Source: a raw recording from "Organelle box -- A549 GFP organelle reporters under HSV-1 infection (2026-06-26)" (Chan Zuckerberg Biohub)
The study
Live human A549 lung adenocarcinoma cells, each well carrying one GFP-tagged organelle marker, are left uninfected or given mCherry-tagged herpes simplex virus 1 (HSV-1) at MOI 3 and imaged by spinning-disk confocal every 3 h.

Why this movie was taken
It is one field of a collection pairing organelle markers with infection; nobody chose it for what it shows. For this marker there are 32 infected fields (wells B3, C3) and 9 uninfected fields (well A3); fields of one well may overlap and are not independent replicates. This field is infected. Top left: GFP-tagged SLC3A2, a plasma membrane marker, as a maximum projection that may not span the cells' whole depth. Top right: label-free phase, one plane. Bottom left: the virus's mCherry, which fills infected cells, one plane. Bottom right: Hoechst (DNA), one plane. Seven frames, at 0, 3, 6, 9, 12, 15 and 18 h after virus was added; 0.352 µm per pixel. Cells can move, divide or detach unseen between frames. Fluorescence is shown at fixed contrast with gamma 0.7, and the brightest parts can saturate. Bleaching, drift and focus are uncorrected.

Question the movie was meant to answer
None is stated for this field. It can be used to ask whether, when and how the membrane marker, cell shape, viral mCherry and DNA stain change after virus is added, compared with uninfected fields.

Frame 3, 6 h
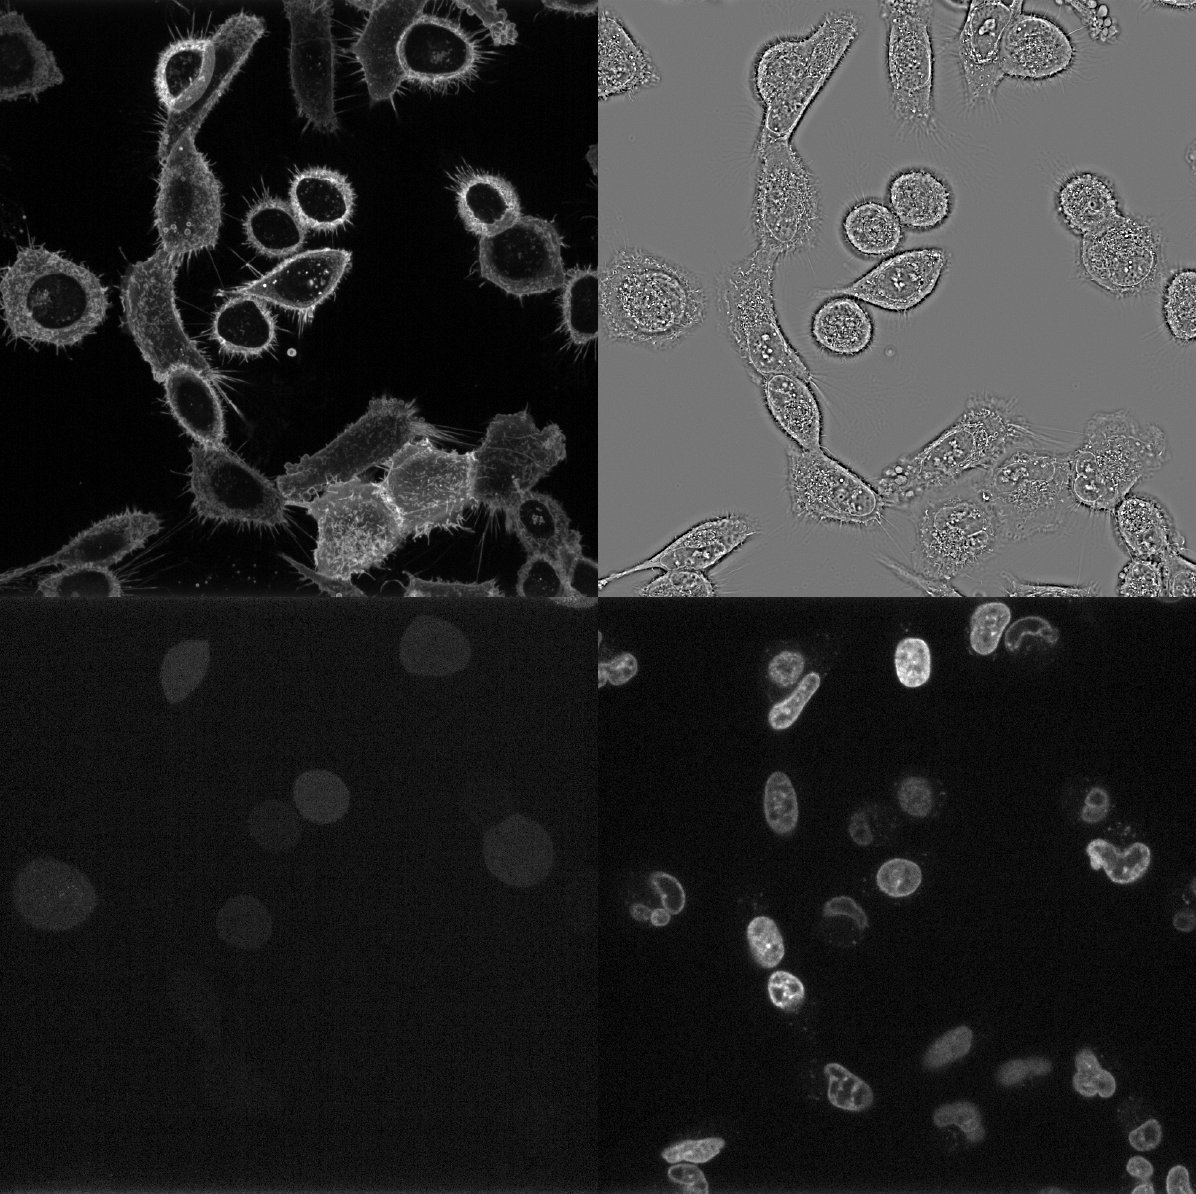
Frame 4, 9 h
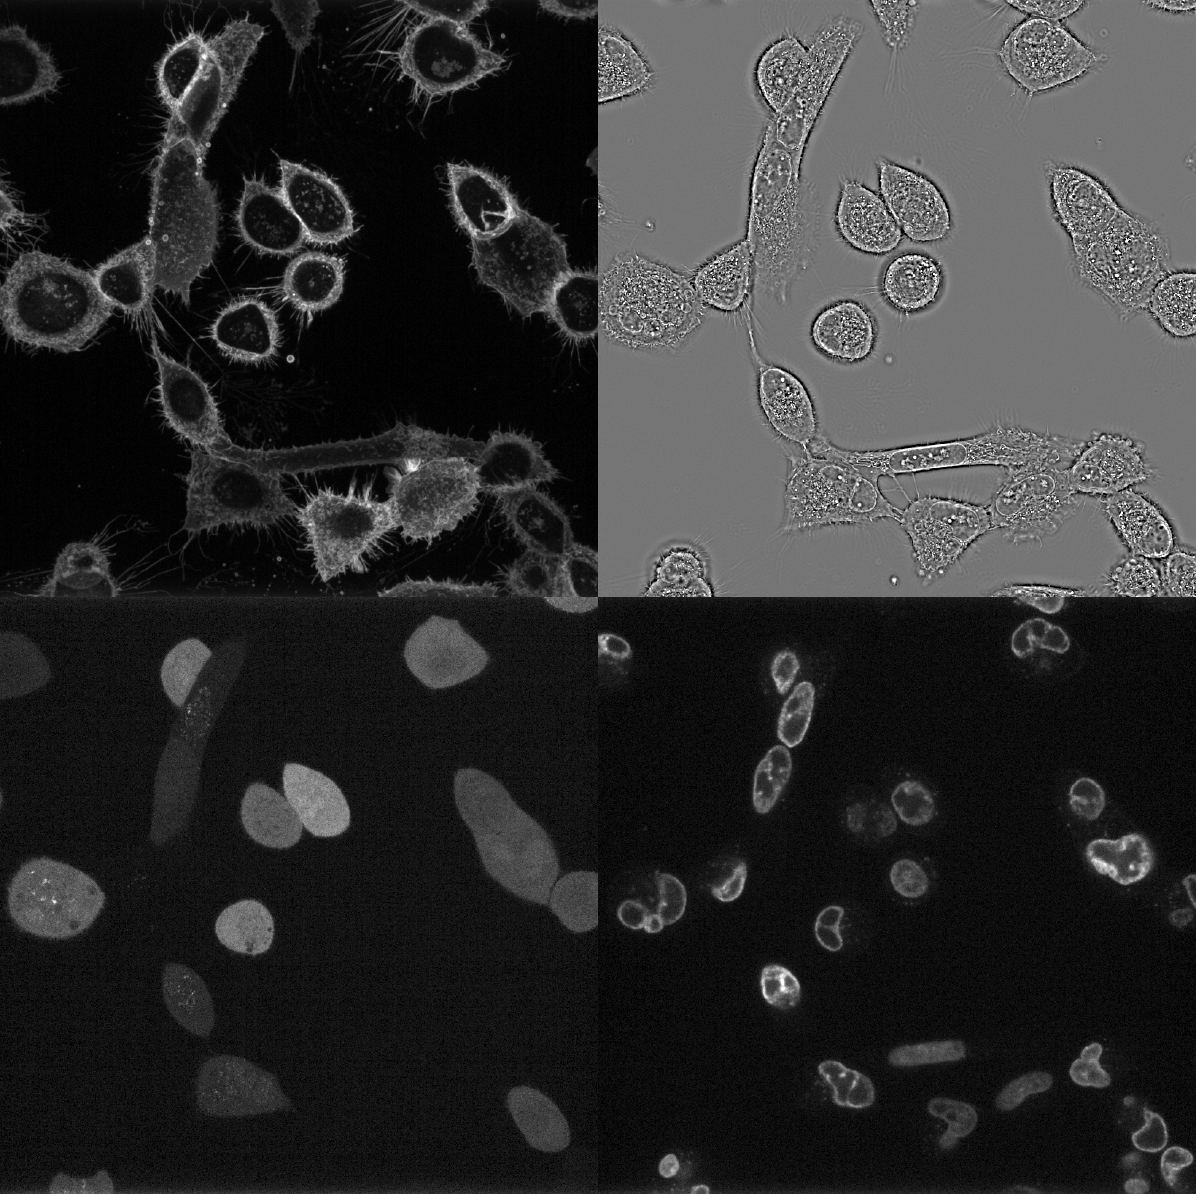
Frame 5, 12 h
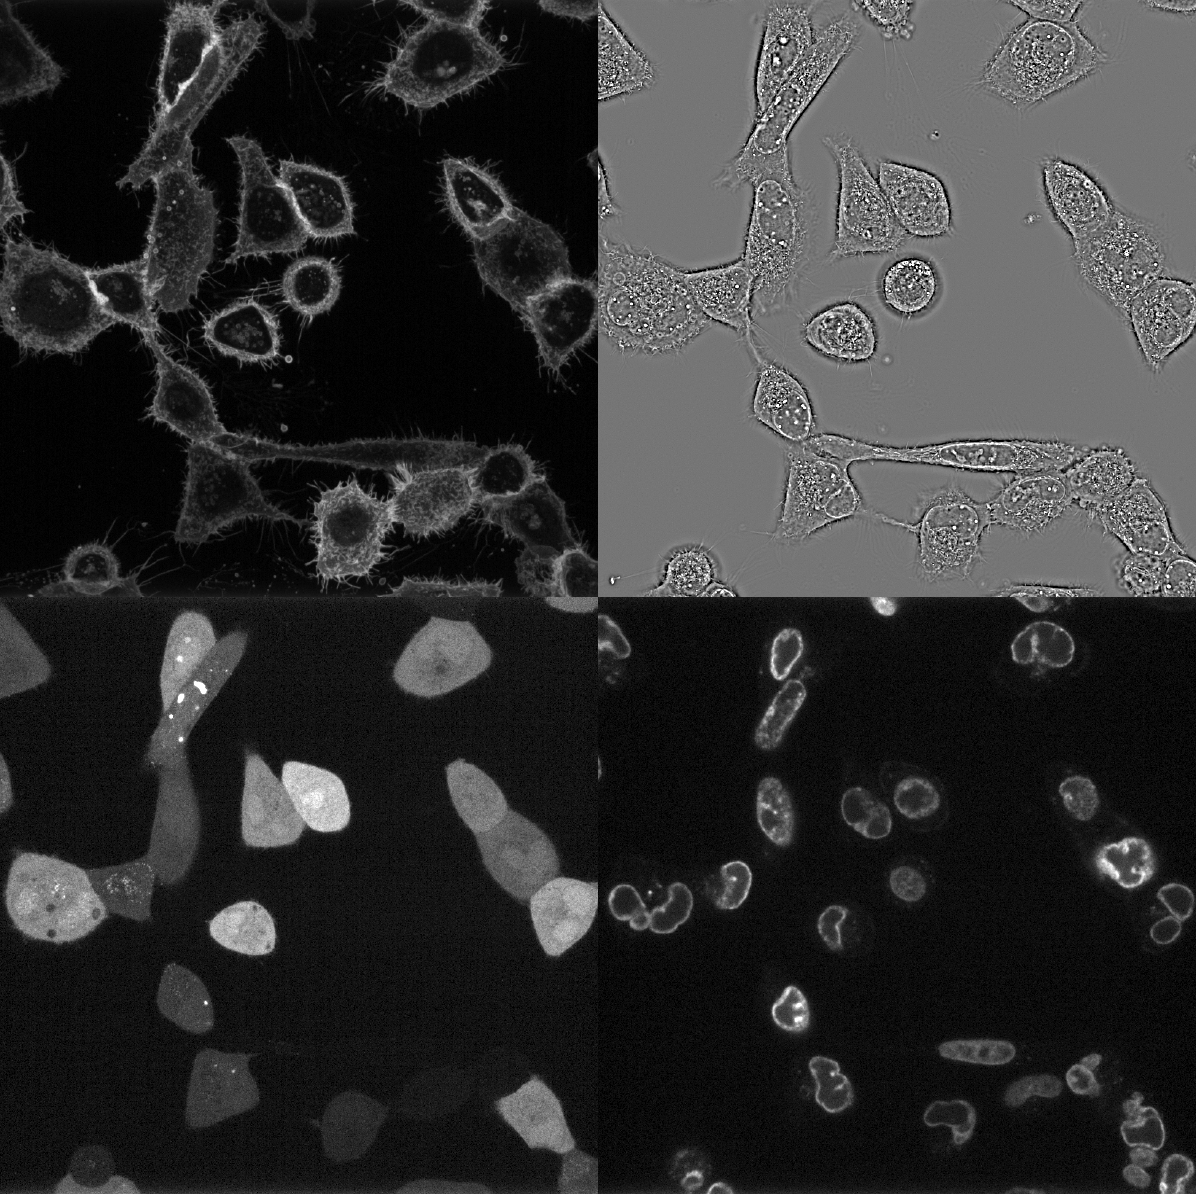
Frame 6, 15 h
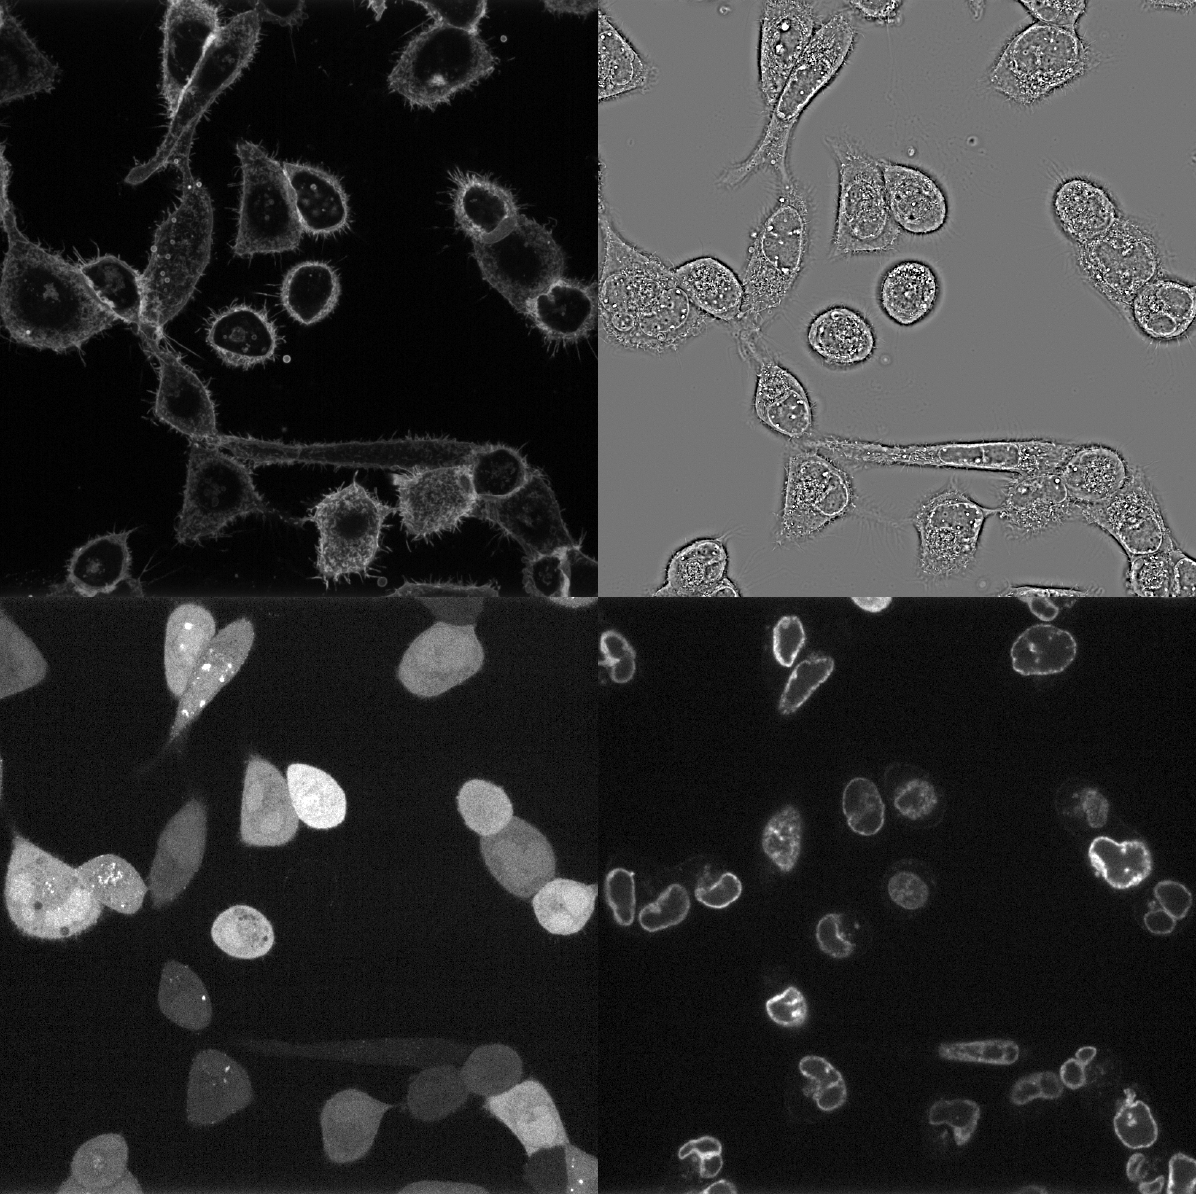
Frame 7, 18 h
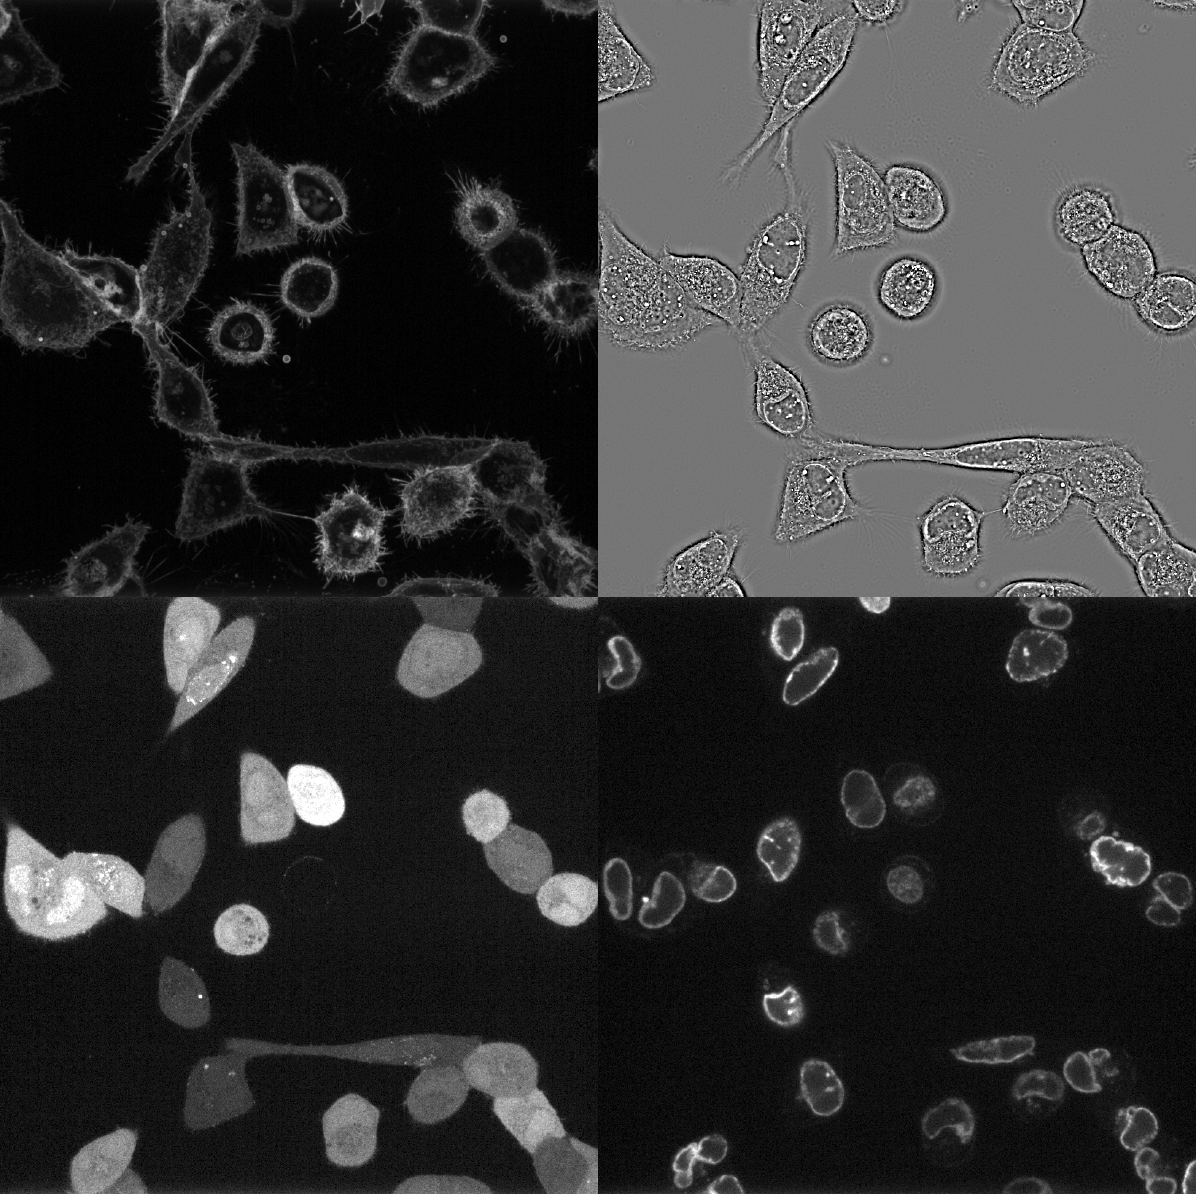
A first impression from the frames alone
MCherry specks become large bright bodies, then finer material along the inside of the nuclear rim. Seen: fine specks at 9 h are followed by several large bright bodies at 12 h, bodies spread around the nuclear margin at 15 h, and finer mCherry along the inside of the Hoechst rim at 18 h. The background says only that mCherry fills infected cells, so this localisation is unexplained. Inference: tagged viral product may coarsen into nuclear assemblies that later disperse or move to the nuclear edge, where capsids are known to exit. Aggregation followed by a change of focal plane is the main alternative.

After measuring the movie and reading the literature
Herpes mCherry forms bright clumps inside infected nuclei
In one herpes-infected nucleus, and similarly in six of eight other hand-picked regions, fine red viral specks are followed hours later by larger clumps; this resembles known clumping of a tagged viral protein, and a later move to the nuclear edge was not shown.

The last step claimed by the first reader is not shown: at 18 h body signal is not concentrated along the rim of the target nucleus (0.23-0.31 within 5 pixels of its edge, 0.41 expected by area). mCherry was recorded in one plane every 3 h, so dispersal cannot be told from rotation or a change of section. z-stacks, the identity of the tag and capsid co-staining are needed and are absent.

The first part holds. In one elongated infected cell, fine nuclear specks at 9 h are followed at 12 h by five compact bodies, the largest 13 and 7 µm², then by smaller ones at 15 and 18 h. A size measure that does not depend on brightness gives the same order: median 0.81, 3.84, 1.61 and 1.24 µm². Saturation makes the 12 h sizes approximate, and at the lowest threshold the decline disappears in area, because nucleoplasmic mCherry is then counted. Total in-plane nuclear mCherry keeps rising (147 to 1005).

Such specks or bodies occur in all three other infected movies, in both infected wells: 29 of 78 scored mCherry-positive nuclei at 18 h in four fields, and 0 of 58 nuclei at 18 h in two uninfected fields from one well. The sequence is a narrower claim. In eight other hand-picked regions, median body size rose after first detection in six and not in two. Late shrinkage resembling the target appears in one of eight, partly. Over all nuclei bodies lie somewhat nearer the edge than chance, equally at 15 and 18 h (39 and 40 of 52), so a late move outward is not seen. Phase density does not independently identify the bodies.

The likeliest explanation is nuclear aggregation of an mCherry-tagged viral protein. The nearest paper opened, Nagel 2012, reports small nuclear flecks and large aggregates of fluorescent VP26 in HSV-1, dependent on tag, cell and stage; a review calls these assemblons dead-end aggregates. Live VP26-mCherry capsids entering marginal chromatin by 12 h are also published. That our tag is VP26 is inferred: the record names no gene, says mCherry fills cells, and 49 of 78 nuclei score no bodies. Coalescence, reversibility and any connection with capsid exit remain untested.

The bodies are not a projection or display artefact, since mCherry is a single plane at fixed contrast and controls are empty; the late loss could be a sectioning effect. What is left as possibly new, reversible bodies, rests on two cells and is unlikely (8%).

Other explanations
1. Real dispersal at 12-18 h with transfer to the inner nuclear edge for exit, about 8%. For: body signal 129 to 46 while total nuclear mCherry rises; C_3_8 a saturated px 42 to 6 and largest half-max body 10.5 to 5.5 µm² with a ring of dots by eye. Against: no rim enrichment in the target, 1 of 8 other regions, no late rim shift across nuclei.
2. Focal plane or nuclear rotation accounts for most of the late change, about 55% for that step only. For: one mCherry slice every 3 h, moving cell, Hoechst core/rim 0.48 at 12 h to 0.27 at 18 h. Against: part of that Hoechst change is expected chromatin displacement; the upper cell's ratio goes 0.28, 0.28, 0.39, so the whole field did not shift alike. Not testable without z-stacks.
3. mCherry filling replication compartments, about 10%. For: broad bright nuclear areas and some large half-max areas (up to 38.7 µm² in B_3_12 (70,245)) are such areas rather than compact bodies. Against: the target's bodies are compact and bright in a weakly labelled nucleus.
4. Cytoplasmic vesicles above or below the nucleus, about 7%. Some cytoplasmic dots exist; one plane cannot exclude individual misassignments. Not camera noise or autofluorescence: 0 of 2 controls.

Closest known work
Nearest, opened in passages: PMC3432071 (Nagel 2012). Fluorescent VP26 in HSV-1 gives small nuclear flecks and large nuclear aggregates depending on tag, cell type and stage; wild type and mRFP-VP26 also aggregate late. Same: flecks and large bodies in infected nuclei, variable between cells. Differs: known tag, fixed cells for aggregate scoring, Vero/RPE.
PMC4664988 (review, opened): assemblons as dead-end aggregates of capsid proteins; mCherry-VP26 aggregates less than EGFP (pseudorabies virus, fixed 6 h).
PMC8673650 (opened in passages): live HSV-1 VP26-mCherry with Hoechst, individual capsids at 4, 8, 12 h, more entering marginal chromatin by 12 h. Differs: no large bodies followed in one nucleus.
Abstract only: PMC2913958 (VP26 mutant capsid aggregation), PMC5378911 and PMC6832731 (chromatin marginalisation).
Left as new: only following the same nuclei live in A549 cells, and the unproven possibility that bodies shrink.

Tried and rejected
- Late dispersal as a general step: excess 15 to 18 h in the 8 hand-boxed regions (C_3_8 a included) fell slightly in 4 (104.5 to 94.0, 156.5 to 145.3, 95.0 to 91.9, 103.3 to 97.9) and rose in 4 (73.0 to 110.3, 188.8 to 216.5, 131.9 to 145.0, 127.1 to 144.4) (order C_3_8 a, B_3_12 LL, C_3_1 (300,420), B_3_12 top-left, then C_3_8 b, B_3_12 (70,245), C_3_1 LR, main left). Boxes are cruder than nuclear masks, saturated, and bodies were not tracked singly.
- Late shift to the rim: bodies are modestly nearer the edge than shape-preserving placement at 15 h (39 of 52 nuclei) and equally at 18 h (40 of 52), 22 of 33 at 12 h. A general preference, no clear late shift; nuclei recur between frames.
- Phase density as independent proof: bodies in the target look phase-bright at 12 and 15 h (139.9 vs 117.8; 161 vs 121) but not at 9 h (99.7 vs 118.6) and hardly at 18 h (124.5 vs 121.8); null over nuclei (percentile 0.48-0.54).
- First target segmentation merged neighbours; discarded and redone.
- Projection, averaging or display: mCherry is one plane, not a projection or average, so projection cannot create the bodies, but a slice can hide or reveal them. Contrast is fixed and controls have no bodies; saturation and gamma affect sizes, hence linearising and half-maximum sizes.

